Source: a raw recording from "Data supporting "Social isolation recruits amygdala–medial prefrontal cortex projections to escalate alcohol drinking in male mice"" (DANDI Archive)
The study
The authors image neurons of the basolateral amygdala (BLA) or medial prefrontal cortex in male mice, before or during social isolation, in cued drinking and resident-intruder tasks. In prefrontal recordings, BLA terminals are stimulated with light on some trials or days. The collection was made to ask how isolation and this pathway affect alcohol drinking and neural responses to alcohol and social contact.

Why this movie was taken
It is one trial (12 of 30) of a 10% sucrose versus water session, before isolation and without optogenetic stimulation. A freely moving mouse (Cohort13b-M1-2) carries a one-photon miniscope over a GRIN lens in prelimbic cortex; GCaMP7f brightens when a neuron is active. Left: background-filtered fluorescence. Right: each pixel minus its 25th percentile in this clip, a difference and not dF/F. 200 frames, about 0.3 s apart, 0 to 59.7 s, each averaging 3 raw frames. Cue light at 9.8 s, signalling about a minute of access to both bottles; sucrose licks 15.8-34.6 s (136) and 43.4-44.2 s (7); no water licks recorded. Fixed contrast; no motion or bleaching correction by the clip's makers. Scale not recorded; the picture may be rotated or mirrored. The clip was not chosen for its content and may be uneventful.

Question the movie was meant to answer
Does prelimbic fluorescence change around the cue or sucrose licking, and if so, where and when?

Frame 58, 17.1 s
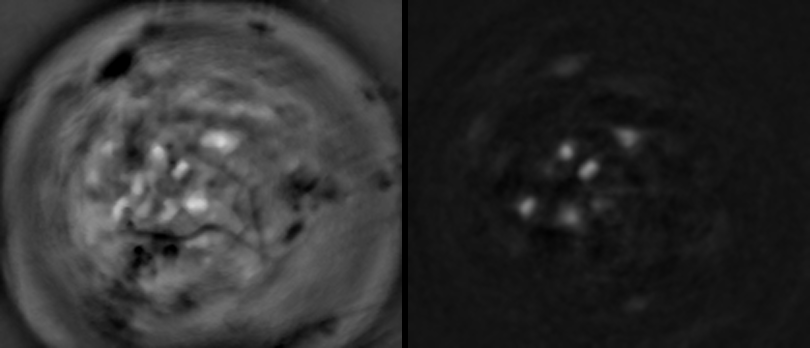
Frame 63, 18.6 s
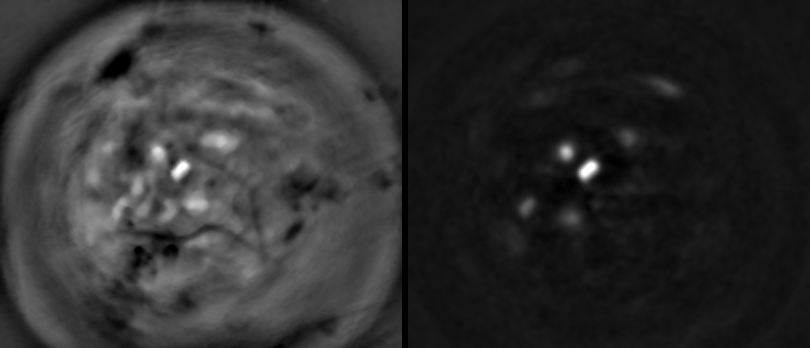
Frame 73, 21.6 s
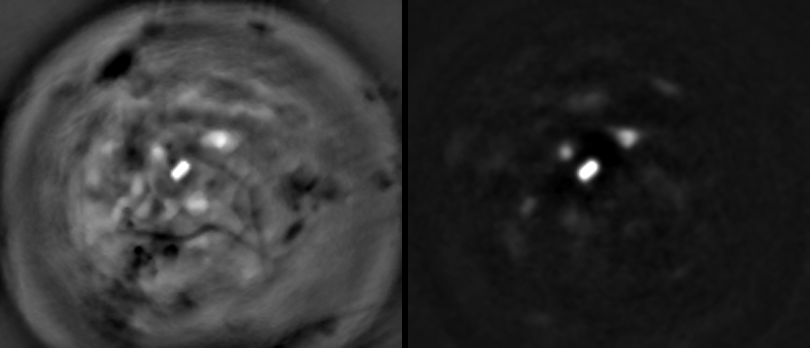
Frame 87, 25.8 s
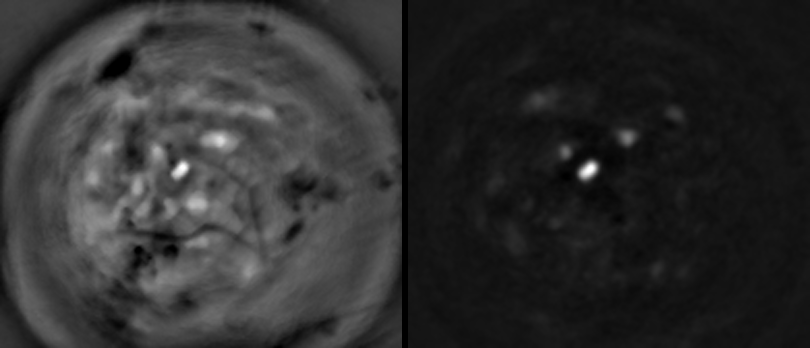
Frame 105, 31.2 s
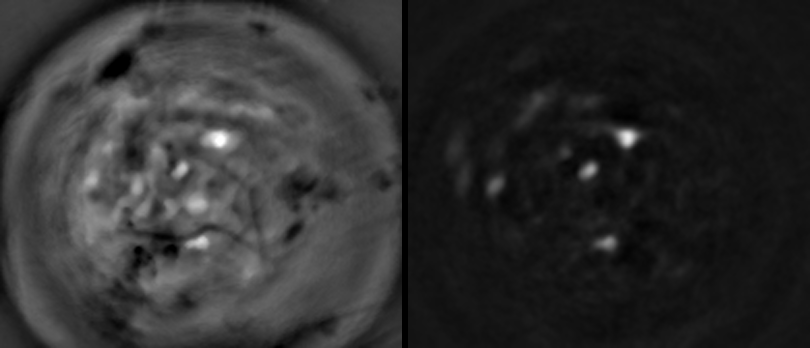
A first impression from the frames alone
One neuron follows the long drinking bout, with a fade that quickens after licking ends, but ignores the brief second visit. Seen: it rises from the first licks, saturates by about 18.3 s, is widest near 20.4 s and stays visible throughout the bout. Per the notes, its fade constant is 9-10 s during licking (about twice the clip's median of 4.6 s) and about 6 s afterwards. Seven licks at 43.4-44.2 s do not raise it. Inference: sustained but adapting firing tied to consumption, perhaps gated by bout length, thirst or reward value rather than by each lick. Saturation hides the true peak, and a single bout cannot establish tuning.

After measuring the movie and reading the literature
Prefrontal cell marks drinking's start, not its length
In one trial, one prefrontal cell lit up at the first sucrose licks, peaked about 4.6 seconds later and faded while the mouse kept drinking, and it did not respond to a seven-lick second visit; whether the fade itself reflects drinking is unsettled.

When the mouse began its long sucrose visit, a cell near the centre of the field brightened from baseline within about 0.4 s of the first recorded lick. The image moves by no more than 0.05 pixel, and both panels show the rise, so this onset is real: one cell, one bout, one trial.

That the cell follows the bout is not what the pixels show. Its core is clipped from about 18.3 to 25.5 s, which makes a false plateau. Unsaturated flank pixels peak at 20.4 s and decline steadily; about four fifths of the signal is gone before licking stops. The same rebuilding on four artificially clipped cells recovered peak times within 0.6 s. With assumed indicator decays of 2-5 s, drive late in the bout is 7-19% of its onset value: weak, not zero.

The quicker fade is also real. It changes from about 8-9 s to 4-6 s, breaking at 35-37.7 s, just after licking stopped at 34.6 s. Whether drinking causes this is undecided. Of 94 long decays in six movies, 15 speed up as much, and 7 of 19 decays wholly outside licking are as slow as 8 s or more, which meets the first reader's refutation test in other cells. But the evidence is not all one way: 10 of 26 decays spanning a lick end speed up by 1.5-fold or more, against 2 of 19 outside and 0 of 13 inside. With lick ends shifted in time, 9 of 25 against 21% expected gives p=0.08. I therefore keep adapting firing at about 30% beside onset activity plus clearance at about 55%.

The seven-lick visit gave -0.1 units against +28.5. Five of 25 regions rose at the first visit and none of those rose at the second, but two others rose only at the second. Few cells rose at both visits in the other movies either: 1 of 26, 2 of 61 and 1 of 60. So a miss is common and needs no special gate. Bout length itself cannot have gated the onset, which is large within about a second. Six onsets cluster at the first lick (p=0.005-0.01 at all settings), but in 1 of 4 lick-timed movies, and the stricter count of rising cells gives p=0.08.

Cause and mechanism are untested: no further trials, raw frames or matched cell are available. The source paper reports prelimbic sucrose responses at population level, and rat recordings already show more bout-onset than bout-offset neurons, 25.3% against 6.8% (PMC3622888). This is an ordinary example of known activity, and only the missing response to a short visit, seen once, is left to test.

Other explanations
(1) Sustained but adapting firing that ends with licking: about 30%. For: slope break, estimated drive not zero late in the bout (7-19% of onset), 10 of 26 lick-end decays accelerating. Against: most drive is in the first 4-5 s; 7 of 19 decays outside licking are equally slow in their first half (8 s or more); shift test p=0.08.
(2) Coincidence with the bout: about 15%. One bout; target p=0.035 among 24 cells, uncorrected; onset cluster in only 1 of 4 movies. Against: 6 onsets at the first lick, p=0.005-0.01 at every threshold.
(3) Use-dependent indicator slowing: may add to the explanation; untested here. PMC12045362 reports jGCaMP7f decay of 77 ms after 1 spike and 126 ms after 10, far shorter than these seconds.
(4) Bout length gating the onset: unlikely, because the cell is already up 20 units within about 1 s; planned length or motivation is not excluded.
(5) Artefact: clipping made the plateau; neighbours' filter surround was modelled and does not remove the slope change; motion excluded.

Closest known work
Nearest opened: PMC3622888, rat rostral prelimbic spikes; about 30% of neurons modulated by lick bouts, 25.3% at onset and 6.8% at offset. Same: prefrontal activity tied to bout onset more than offset. Differs: rats, spikes, water reward, many trials. What is left as new is only the missing response at one seven-lick visit, n=1. PMC13633117 (opened): same data, population-level sucrose responses. PMC12045362 (opened): spike-number-dependent slowing of jGCaMP7f, much shorter times. PMC4375994 and PMC4620145 (not opened; abstracts only): prelimbic inactivation reduces persistent licking; mPFC modulated at consummatory lick initiation.

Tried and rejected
Neighbour surround as cause of the late fade: correction changed time constants by less than 1 s. One exponential with free baseline over 26.7-42 s needs a baseline of -9 to -16 units; over 21-60 s it fits the rebuilt trace reasonably (tau 8.2 s, RMS 2.4), which favours plain clearance. Motion and repeated frames: none. Cell matching to the same mouse's isolation session: by eye, no claim. An earlier decay list had overlapping entries (102); it was de-duplicated to 94. Duration-matched lick-end comparison: 3 of 4, 3 of 8 and 3 of 13 spanning against 5 of 21, 2 of 21 and 0 of 4 not spanning; cells too few to decide. The averaging of 3 raw frames (0.3 s) could hide faster structure and limits onset timing to about 0.3 s, but cannot create a 25 s signal; the 60 s excerpt of one trial could have made one chance event look like tuning; the percentile baseline affects the right panel only, and the left panel shows the same event.

